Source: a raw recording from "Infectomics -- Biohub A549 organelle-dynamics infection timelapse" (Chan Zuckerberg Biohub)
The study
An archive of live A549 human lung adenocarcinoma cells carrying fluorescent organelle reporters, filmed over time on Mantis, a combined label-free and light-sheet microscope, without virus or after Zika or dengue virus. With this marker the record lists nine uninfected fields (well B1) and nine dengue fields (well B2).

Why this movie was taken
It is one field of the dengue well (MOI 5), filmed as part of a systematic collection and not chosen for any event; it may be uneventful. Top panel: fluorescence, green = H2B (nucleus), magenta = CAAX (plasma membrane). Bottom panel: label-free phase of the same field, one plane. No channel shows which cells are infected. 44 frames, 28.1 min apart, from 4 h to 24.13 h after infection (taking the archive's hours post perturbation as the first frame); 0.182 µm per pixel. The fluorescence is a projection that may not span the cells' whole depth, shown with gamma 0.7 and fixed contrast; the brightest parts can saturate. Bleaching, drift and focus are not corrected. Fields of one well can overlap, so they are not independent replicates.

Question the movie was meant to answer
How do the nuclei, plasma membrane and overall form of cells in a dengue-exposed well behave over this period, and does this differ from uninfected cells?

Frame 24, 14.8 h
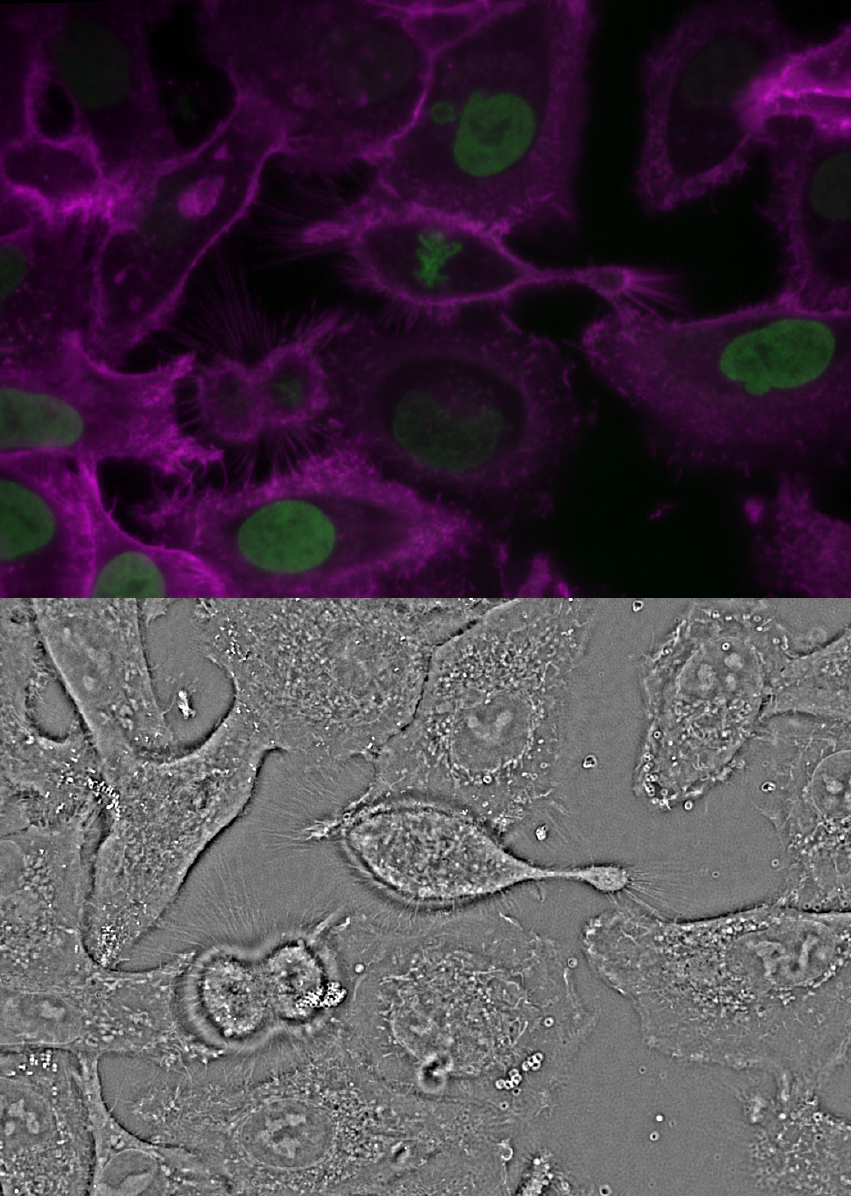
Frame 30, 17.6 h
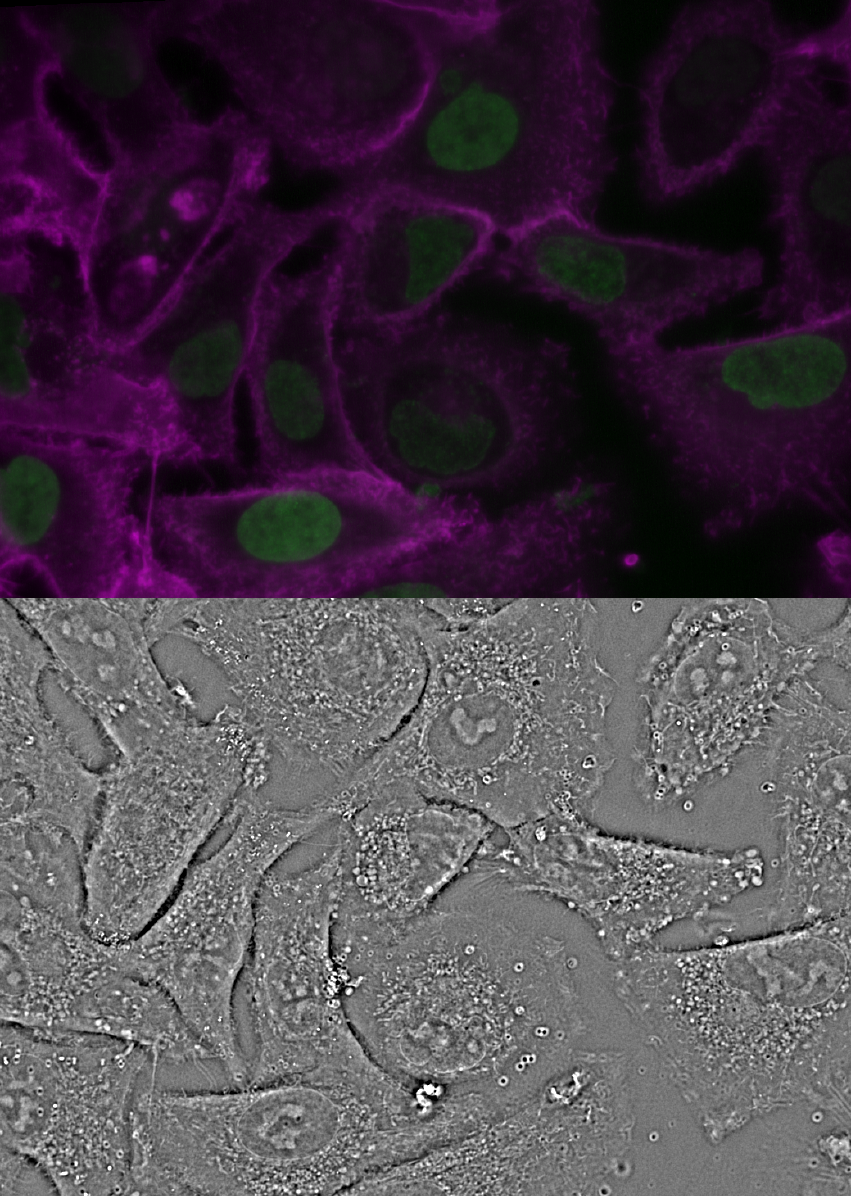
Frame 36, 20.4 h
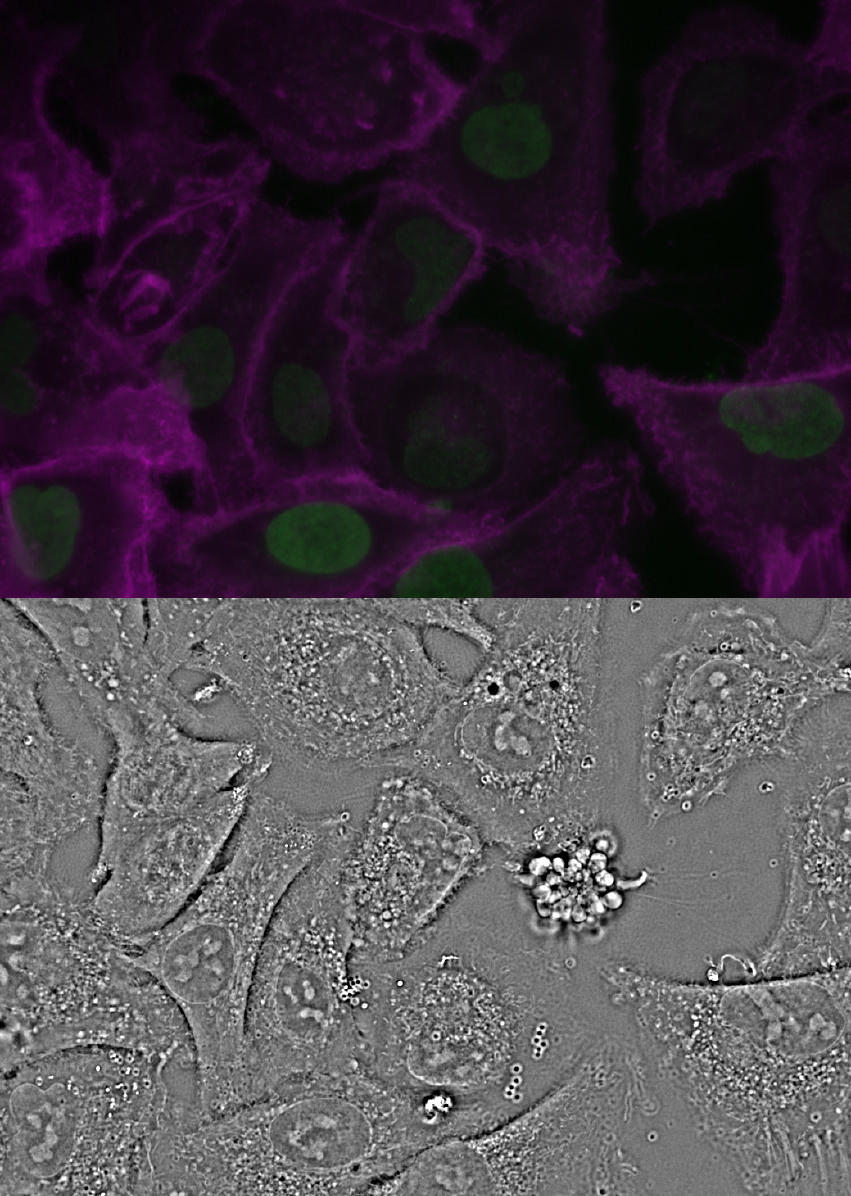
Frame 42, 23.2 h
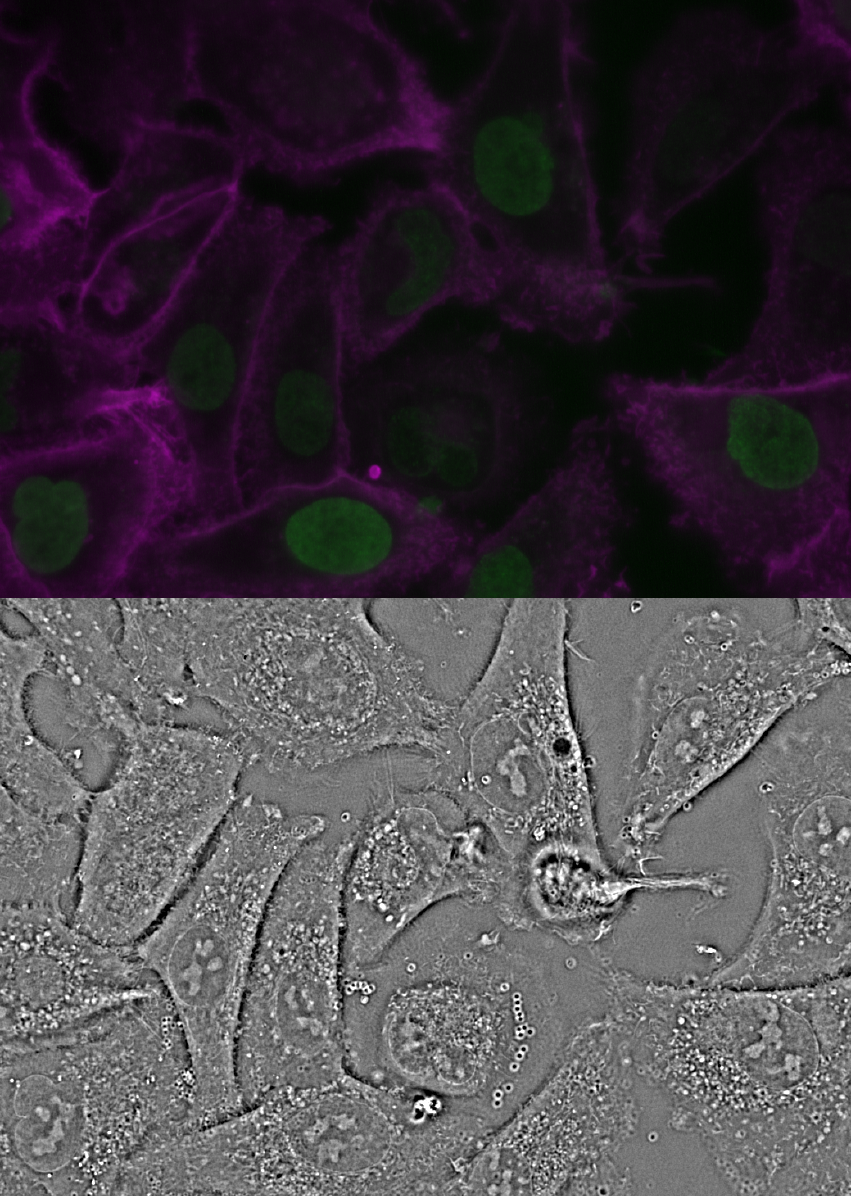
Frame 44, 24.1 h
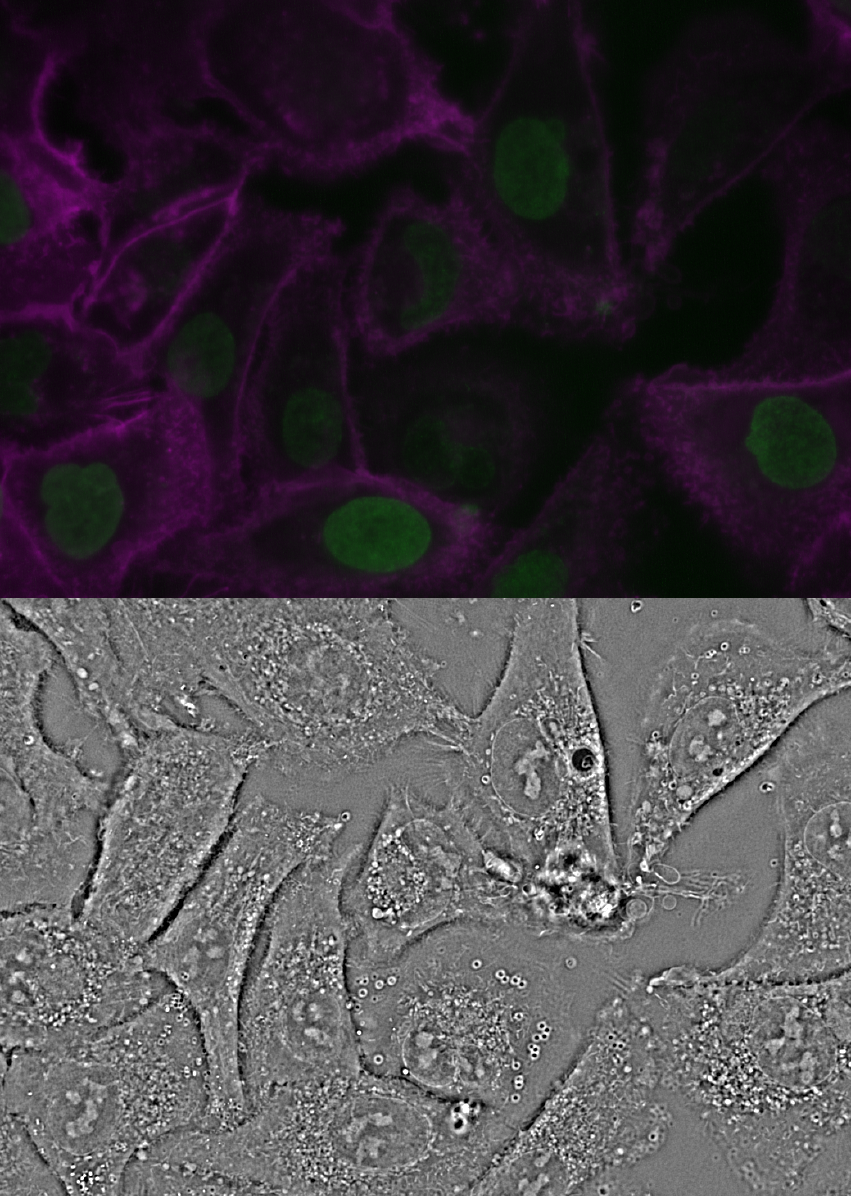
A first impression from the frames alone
A cell that had stayed put for many hours extends a long taut edge to the corpse soon after the death. Seen: this cell stays compact at the upper right from 4 h to about 20.9 h, apart from edge ruffling. By 21.8 h, within about 1.5 h of the neighbour's collapse, it has a long straight margin running to the remnant and keeps it to 24.1 h. The budded cell reaches the same remnant from another side. Known: epithelial cells can act as non-professional phagocytes, and dying cells can release attractants or pull on neighbours through adhesions. Inference: attraction, traction from the contracting corpse or simple spreading into vacated space could explain the convergence. The long previous immobility makes chance less attractive, but this is one event.

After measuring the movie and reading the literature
A wandering cell touches its dead neighbour
One cell reached a neighbour's remains about an hour after that neighbour died, but it had made a similar excursion seven hours earlier and was already advancing before the death, so although its last step was its fastest, this single event does not show that the death drew it in.

What would settle the cause, many deaths sampled every minute or two, deaths in uninfected wells and blocking of signals, could not be run. What follows is one cell and one death.

A daughter cell born near 15 h rounds up into blebs between frames 35 and 36 (19.9-20.4 h), and fragments with H2B signal follow. This looks like apoptosis, an inference from form. The upper-right cell, across a gap, has a free tip at frame 37. At frame 38 it has become a pronged process touching the corpse and the budded cell's lamella, and by frame 39 its lower-right margin is straight. The projection could hide differences in height, but the phase plane agrees on the timing.

The argument built on this fails on its premise. The cell had not stayed put: its nearest edge came within 2.8 µm of the later contact point at about 12.9 h with no corpse there, withdrew to 12.7 µm at frame 31, and was returning before the death (10.8 µm at frame 34, 8.7 at 35). The nucleus drifted the same way, 38.1 to 34.4 µm over frames 31-35. Edge filling was as high from frame 33, before the collapse (0.41), as from 36 and 37 (0.42, 0.38). The first reader's own refuting condition, onset before collapse, is met.

Some measurements go against my reading. From its own outline the cell advanced 8.0 µm into frame 38, the largest of 34 steps; the previous largest was 6.6 µm, with no corpse. Patches of at least 8 µm were 16 of 2,353 in controls. Filling near corpses exceeded filling farther away in 6 of 8 death-frames, though these share deaths and the strongest field had three cells rounding at once. Death-triggered protrusion, or contact followed by traction, thus remain possible.

Others favour the ordinary. The nuclear move of 7.6 µm over two frames was matched or exceeded in 70 of 819 control segments. Taut dark margins occur in uninfected cells with no corpse. Gaps reopen at frames 39-41 and 43, and the debris lies with the budded cell. No death was seen in three uninfected fields viewed at every third frame, so any link to dengue is untested.

The record is silent. The nearest paper, PMC7810754, already reports edges moving towards apoptotic neighbours in MDCK monolayers; PMC13522565 shows epithelial protrusions onto corpses in zebrafish. What is left as new is a gap between the cells, without proof of a response. My reading is migration already under way, perhaps hastened by the collapse or by contact: low interest.

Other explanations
1. Death-triggered protrusion (apoptosis-induced lamellipodia or crawling), or attraction by released signals (about 22%, untested). For: largest advance of 34 steps within about 1 h of collapse; the budded cell also spreads onto the remnant; 6 of 8 near-over-far. Against: onset before collapse, gaps reopening, confounded bias elsewhere.
2. Contact then traction or bridging (about 20%, force not measured). For: prongs attach at frame 38 and the nucleus moves from 31.1 to 23.6 µm over frames 37-39. Against: the nucleus holds its place when the gap reopens.
3. Engulfment by this cell (about 2%): H2B-positive debris lies on the budded cell's side.
4. Display, overlap or drift artefact as the whole story (about 1%): fixed debris and the phase plane argue against it.
A dengue-specific response cannot be tested: infected cells are unmarked and no control death was seen.

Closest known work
Nearest: PMC7810754 (opened by passages). MDCK monolayers; neighbours of apoptotic cells put out Rac1-linked lamellipodia, with directional edge movement towards the extrusion site that outlasts spontaneous fluctuations. Same: a neighbour's edge moves to a dying epithelial cell. Differs: cells in contact, many events, caspase and Rac readouts; here a cell across a gap, 1 event, already advancing. Left as new: only the gap and the cell line, and neither is established here as a response.
PMC13522565 (opened by passages): zebrafish epithelial phagocytic cups and 'epithelial arms' that push apoptotic targets; basal protrusions also occur independently of apoptotic cells. Differs: in vivo, pushing, engulfment.
PMC5712531 (opened by passages): review of non-professional phagocytes, including airway epithelium; no such edge kinetics.
PMC10837083 (abstract in search only, not opened): neighbouring enterocytes engulf Salmonella-infected cells.

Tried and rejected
Kymograph; CAAX masks; new-area patch speeds in six movies, which understate advances next to other cells and were supplemented by own-cell advance; corpse-centred filling with random centres, confounded by corpse geometry and simultaneous rounding. First nuclear tracking merged membrane rim and was replaced, whose frames 43-44 merge with the tip and are not used. A first run of the last comparison returned no output and was rerun. Control nuclear tracks use nearest-neighbour linking, were not overlaid for checking, include dividing cells and may contain some wrong links. Whole-field phase correlation gave shifts of up to about 12 px that glass debris does not show. Tip distance after frame 38 is uninformative because masks merge; gaps were read from a check.

